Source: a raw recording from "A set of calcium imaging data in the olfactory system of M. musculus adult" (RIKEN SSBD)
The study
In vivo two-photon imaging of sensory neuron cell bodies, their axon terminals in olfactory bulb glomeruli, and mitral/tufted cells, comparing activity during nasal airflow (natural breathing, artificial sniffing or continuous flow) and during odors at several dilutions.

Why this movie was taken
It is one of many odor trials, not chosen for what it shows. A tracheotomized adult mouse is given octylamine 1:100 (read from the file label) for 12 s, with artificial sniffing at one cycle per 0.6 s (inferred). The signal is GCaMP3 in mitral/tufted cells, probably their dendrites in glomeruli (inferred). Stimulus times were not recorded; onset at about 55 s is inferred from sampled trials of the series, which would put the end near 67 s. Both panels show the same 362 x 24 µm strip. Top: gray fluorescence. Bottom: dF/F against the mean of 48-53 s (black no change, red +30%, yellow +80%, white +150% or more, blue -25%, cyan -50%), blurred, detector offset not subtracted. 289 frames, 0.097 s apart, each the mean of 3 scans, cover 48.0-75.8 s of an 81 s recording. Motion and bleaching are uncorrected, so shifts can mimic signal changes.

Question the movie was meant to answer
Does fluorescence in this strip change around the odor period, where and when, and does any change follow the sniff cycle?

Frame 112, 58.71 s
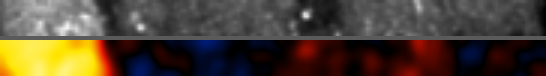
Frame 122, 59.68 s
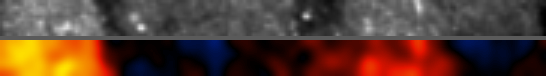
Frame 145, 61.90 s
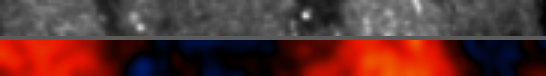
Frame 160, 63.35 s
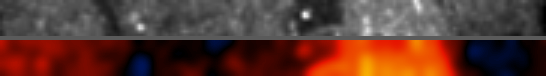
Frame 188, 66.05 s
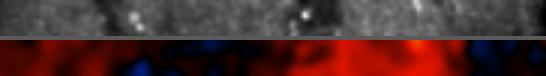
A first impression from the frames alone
A late, sniff-pulsed response builds over seconds and persists almost 9 s after the inferred odor end. Seen: these tufts are below baseline until about 58.2 s, then grow in 0.6 s pulses. They still swing between about 30% and 55% above baseline at 75.8 s, whereas the pre-odor rhythm was only about 5-9%. The first and far glomeruli are back near baseline by then. Inference: either octylamine lingers for a high-affinity receptor, or the odor leaves the glomerulus more excitable so that it amplifies airflow input. The pulsed form argues against simple slow calcium clearance, because much of each pulse clears between sniffs.

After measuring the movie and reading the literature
Smell response pulses on after odor ends
In four of four trials at one site in one mouse's smell centre, one relay station is first quieted by octylamine, then brightens over seconds and keeps pulsing with each artificial sniff, 1.7 to 3.2 times its pre-odor size, for about 8 s after the odor appears to end; the cause is untested.

What is missing comes first: no stimulus log, blank trial, flush or sensory imaging exists here, so the cause cannot be tested. The finding concerns one glomerulus, in four of four trials.

Within that limit the observation holds. The target already follows the sniff before odor. As octylamine arrives near 55.1 s it dims and its rhythm shrinks. From about 58-59 s it rises, and at 73.7-75.8 s in the main movie it swings between about +33% and +56%. Its pulses end 1.7, 1.8, 3.2 and 2.1 times their pre-odor size, with non-overlapping intervals in all four trials; 44 of 44 post-odor troughs lie above the pre-odor range.

Processing is an unlikely source. Each frame averages three scans, and blur and display scaling affect all regions alike. Averaging can shrink pulses but not create them in one region, and the left and right glomeruli gain none in any trial. Drift and saturation are small. The percentages do depend on offset. The clip ends at 75.8 s, so the end of the response is unseen.

Three corrections follow. Only about a third of the elevation clears between sniffs on the gray scale, about 40% on the colour scale, and a slow indicator could itself produce such a pedestal. In three of four trials the peak lies inside the odor. And a middle region also stays raised by about 20% in four of four, with larger pulses in three of four.

Odor end is inferred from tissue: the middle region's sniff phase shifts by 0.23-0.32 cycle during odor and moves back by 0.28-0.39 near 67.2 s, four of four. Excluding the switch itself from the windows does not remove it. A brief left bump follows at 67.5-67.8 s. Persistence is thus about 8 s.

For cause, lingering odorant or a slow sensory tail leads at about 55%. The target keeps the timing it had during odor, slightly later than before odor. Raised excitability gets about 25%. It is favoured by pulses larger relative to brightness after odor than during it, in four of four. It is weakened because, compared with before odor, scaling with brightness is not excluded in three of four, and because two glomeruli gain nothing. Initial suppression sits badly with a simple high-affinity account. Slow calcium clearance as the whole cause is rejected: the right glomerulus falls to a tenth in about 2 s.

The nearest paper opened, PMC8474650, reports complex mitral/tufted dynamics in 62 of 500 glomerular measurements. New here is the sequence of suppression and a sniff-pulsed tail. Both a 2013 afterimage paper and the likely source were unavailable, so even this may be in print. I rank it a repeatable case of a known kind.

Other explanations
1. Raised excitability amplifying clean airflow, about 25%. FOR: pulses grow in target 4 of 4 and middle 3 of 4; middle phase leaves its odor value by 0.28-0.39 cycle toward the pre-odor value (4 of 4); pulse over total fluorescence is larger after odor than during it in 4 of 4, at three assumed offsets, with lower mean in 3 of 4. AGAINST: left and right glomeruli gain nothing, 0 of 8 trial-regions; target phase does not return exactly to its pre-odor value; pulse over total fluorescence, post against pre, is 1.01, 1.07, 1.75, 1.21, and 0.85, 0.91, 1.46, 1.01 if an offset of 0.3 baseline is assumed, so simple scaling with brightness is not excluded in 3 of 4 trials. Gain alone does not predict the pedestal.
2. Odor still delivered at full strength to 75 s, about 5%. AGAINST: middle phase switch, middle step and left bump (67.5-67.8 s), 4 of 4, about 12 s after onset.
3. Disinhibition as early glomeruli fall silent, about 8%: could start the rise at 58 s, less easily sustain it.
4. Slow GCaMP3 clearance as the whole cause, under 3%: right glomerulus falls to 10% of peak in 1.9-2.0 s. But a slow indicator with 0.6 s cycles can blur discrete bursts into a pedestal, so tonic firing is not shown.
5. Motion, focus or spill-over, under 4%: right and left glomeruli gain no rhythm; middle pulses about half a cycle from the target.

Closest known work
Nearest opened: PMC8474650 (passages): 438/500 mitral/tufted glomerular signals return to baseline after odor, 62/500 show complex dynamics not seen in sensory input (on and off, polarity change, off). Same: atypical output dynamics. Left as new: suppression, then a sniff-pulsed rise that outlasts the odor, in one glomerulus.
PMC3761593, Patterson 2013, 'Odor representations... persist as an odor afterimage' (tried, not openable; title): may already cover persistence in principle; not checked.
PMC13116878 (passages): airflow responses vary by glomerulus; cites Iwata 2017 for airflow responses. No post-odor gain in passages read.
PMC13684750 (passages): metabolites give delayed responses, poorly sniff-modulated and sub-second; here strongly modulated and seconds late.
PMC3578271 (passages): off and inhibited responses near glomeruli; here the rise precedes odor end.
PMC4585128 (passages): prolonged odor reduces later responses; opposite sign.

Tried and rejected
The first colour decode used wrong break points and is replaced by; only its gray, shift and timing measures are kept. Gain against brightness scaling: undecided, offset-dependent. Target phase as a separator of lingering odor from airflow: leans to odor-like timing, but within reach of period error. Carry-over from earlier trials: pre-odor slope -0.006 to +0.002 per s, uninformative. Ten searches found no paper with the same effect.

